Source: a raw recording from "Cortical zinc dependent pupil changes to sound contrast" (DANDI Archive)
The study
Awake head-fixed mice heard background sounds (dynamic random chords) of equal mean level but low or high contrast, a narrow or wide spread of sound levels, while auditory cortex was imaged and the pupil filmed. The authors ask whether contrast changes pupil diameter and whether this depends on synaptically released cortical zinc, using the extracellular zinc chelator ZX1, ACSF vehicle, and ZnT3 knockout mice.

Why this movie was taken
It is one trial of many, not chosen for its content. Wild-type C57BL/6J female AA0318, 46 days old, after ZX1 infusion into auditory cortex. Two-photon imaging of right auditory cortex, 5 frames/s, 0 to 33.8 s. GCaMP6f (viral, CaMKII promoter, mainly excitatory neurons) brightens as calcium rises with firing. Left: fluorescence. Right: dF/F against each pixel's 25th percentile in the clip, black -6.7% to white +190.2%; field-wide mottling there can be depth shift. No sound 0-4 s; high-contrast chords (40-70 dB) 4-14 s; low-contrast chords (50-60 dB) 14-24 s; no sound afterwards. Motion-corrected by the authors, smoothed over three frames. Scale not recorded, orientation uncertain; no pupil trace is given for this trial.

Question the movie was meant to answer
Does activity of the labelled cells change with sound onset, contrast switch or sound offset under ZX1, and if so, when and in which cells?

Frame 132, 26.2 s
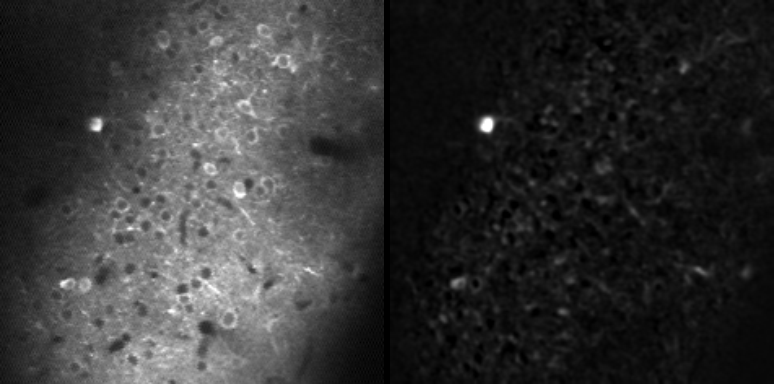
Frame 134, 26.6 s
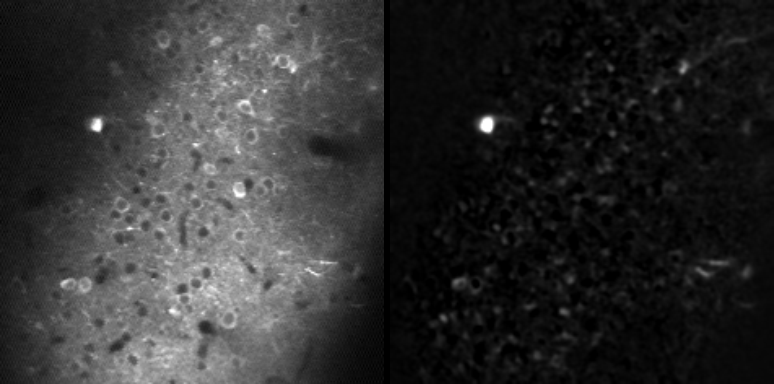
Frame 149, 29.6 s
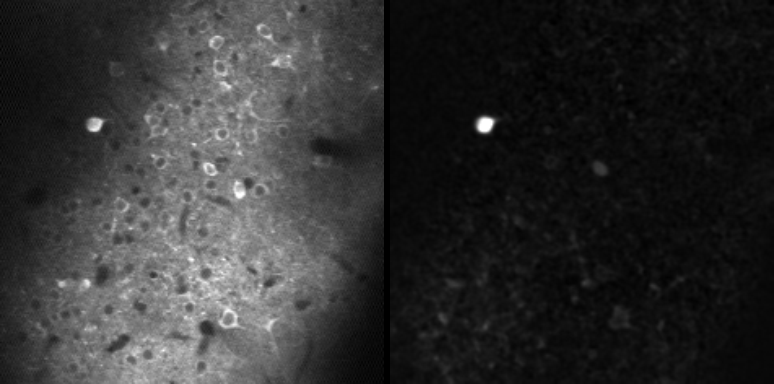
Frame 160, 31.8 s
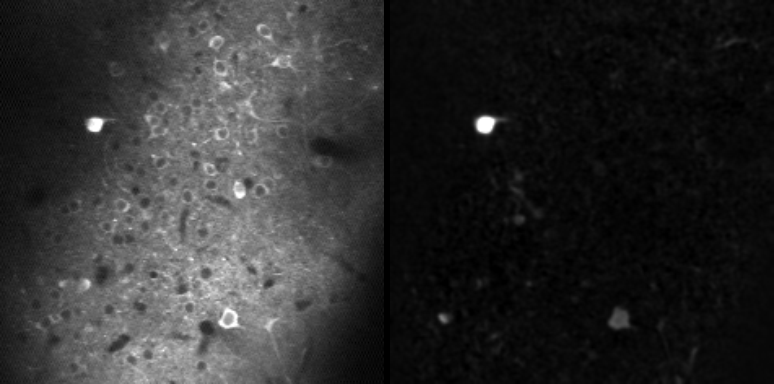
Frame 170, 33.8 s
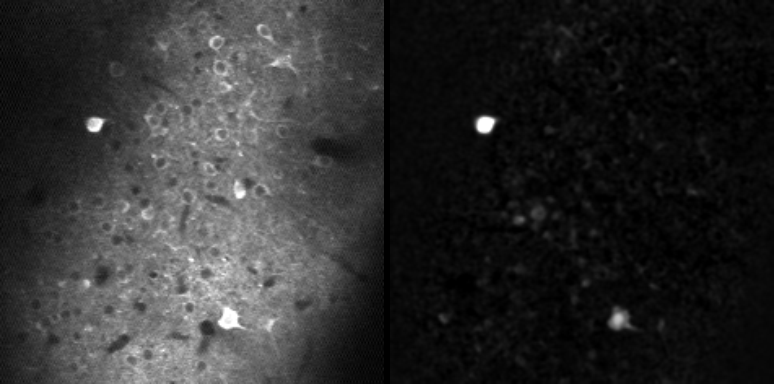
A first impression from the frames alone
A dendrite-like process holds calcium more than a second before the soma it appears to join bursts. Frames: at 30.8 and 31.8 s an oblique process and a small neighbouring body are bright in dF/F, while the place where the soma later appears stays near background. At 32.8 s the soma is strongly bright, and a process lies along what looks like the same line, ending on it. At 33.8 s the soma has fallen below the small neighbour, which was lit in every sampled frame from 30.8 s. Knowledge: a backpropagating spike should load soma and proximal dendrite almost together, whereas local dendritic spikes or clustered NMDA-receptor input can raise dendritic calcium without somatic firing. Inference: this may be a dendritic event that primes or precedes somatic output. Removing zinc's block of NMDA receptors with ZX1 could favour such events, but this trial cannot show that. A process of another cell passing over the soma is the main alternative. Earlier notes describe the processes and the soma separately and do not link them.

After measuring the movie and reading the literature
Cell body lights with its process, not later
A thin process in mouse auditory cortex brightened before the strongest burst of the cell body it seems to join, but the cell body had already lit up weakly about 0.3 seconds after the process, so the claimed silence of more than a second is not there.

Missing first: no z-stack, unsmoothed recording or repeat trial of this cell was available, so whether process and soma are one neuron is untested. The count goes against the claim: a lead of more than a second in 0 of 3 process brightenings of the one cell examined.

The first reader saw an oblique process and small body lit at 30.8 and 31.8 s, an apparently dark soma position, and a strong somatic burst at 32.8 s, and proposed a dendritic event priming somatic output.

The process is real, rising at about 30.5 s to 21-28% dF/F and staying up to about 31.6 s. But the soma is not silent. It reaches 16% at 30.8 s and 26-28% at 31.0-31.4 s, as bright as the process, dips to 14% at 31.8 s, then climbs to 117% at 33.0 s. That first somatic event is matched by 0.17% of placebo discs and survives regression on surrounding tissue. The stills fell on its foot and its dip, on a display running to 190%. This essentially meets the finding's own refutation test.

A smaller effect remains. In that event the process leads the soma by 0.3 s, one to two frames at 5 Hz. Half-rise lags of a second cell here and five pairs in three other movies run from -0.05 to +0.13 s, apart from +0.21 s in one overlapping window; cross-correlation did give one ZX1 soma 2-3 frames behind its processes. There is also a process-only transient at 29.0-29.2 s. At the main burst there is no lead: half-rises differ by 0.05 s, with the soma first. So one of three brightenings leads, one lacks the soma and one has no lead. Partly local dendritic activity, a process of another cell, and faster calcium signals in thin dendrites all remain possible. A parallel line brightening at the same times supports the second; continuity to the soma and the process rise at the burst count against it.

The small body lies on a dark profile, was raised by 29.6 s, moved with field mottling at 13.2 s and does not decay; depth change is likelier than calcium (inference).

Nothing follows about zinc. Process-like transients occur in 5 of 5 other movies, including vehicle, pre-infusion and ZnT3 knockout.

The record has no dendritic analysis; the source paper was not found. The nearest opened work, dendrite-weighted spikes preceding raised activity in CA3 (PMC13475495), and rare local events in V1 (PMC6974354), leave only an unverified single example. I commit to coupled events in one neuron, about 60%.

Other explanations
(1) A process of another cell passing over the soma, about 20%. For: lit alone at 29.0 s; order and ratio change between events; a parallel line about 20 px away brightens at the same times. Against: apparent continuity, near-coincident decline, process rise at the burst.
(2) Dendrite-led or partly local dendritic event in the same cell, about 17%. For: 0.3 s lead, longer than control half-rise lags; process-only event at 29.0 s; changing ratio. Against: no lead at the strong burst; one lead and one process-only event in one cell; 5 Hz smoothed data; thin dendrites report calcium faster than somata; an AA0312 soma also trails its processes by cross-correlation.
(3) Depth shift alone, about 3% for soma and process. For: correlation with the reference image falls from about 0.97 to 0.94 at 30.4-31.0 s, and two parallel lines brighten together. Against: tissue regression leaves process 16-24% and soma about 20%; placebos do not reproduce it. For the small body, depth shift over a dark profile is the likeliest reading (about 65%).

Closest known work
PMC13475495 (passages read), nearest: CA3 pyramidal cells in mice; fast dendrite-initiated calcium spikes with strong dendritic and weak somatic signal, often preceding a general rise in the cell's activity. Same: dendrite-weighted event before stronger somatic activity. Differs: hippocampus, many events, no zinc manipulation. What is left as new here: only a single unverified example in auditory cortex under ZX1.
PMC6974354 (passages read): awake V1 layer 5; dendrite and soma strongly coupled, almost all tuft events seen in the soma, branch-specific events rare and small. Differs: layer 5, sparse labelling, 120 Hz for the single-plane imaging.
PMC6664352 (passages read): review; proximal dendrite calcium rises in milliseconds and decays faster than soma; apparent local signals can be parts of larger events.
PMC5876454 (passages read): ZX1 and two-photon imaging of auditory cortex somata; raises dendritic-versus-somatic zinc effects only as a possible explanation.
PMC8979587 (not opened; abstract start): layer 2/3 branches differ in backpropagation-evoked calcium.

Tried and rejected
NOT RUNNABLE: continuity in a z-stack; onsets in the unsmoothed recording; repeats of this cell across ACSF and ZX1 trials. The first is needed before any same-cell claim.
Could processing produce it? Sparse stills and the 190% display scale produced the supposed silent soma. The 1-2-1 filter spreads onsets by about a frame, the same for soma and process; partial unsmoothing kept the order. The 25th-percentile baseline turns depth shift into apparent dF/F, which probably explains the small body. Projection and averaging across trials were not used.
Lateral motion: within 0.1 px at 28.8-33.8 s. Depth: regression leaves both signals; matching to earlier similar frames was weak (r about 0.3) and not decisive. A soma bump at 25.2-26 s falls in the largest whole-field depth shift (correlation 0.905) and was discarded. The process placebo at the burst gave two answers: 4.8% raw, 0.3% with flank subtraction and a wider exclusion; attachment is favoured, not proved. Control process positions were chosen by eye.

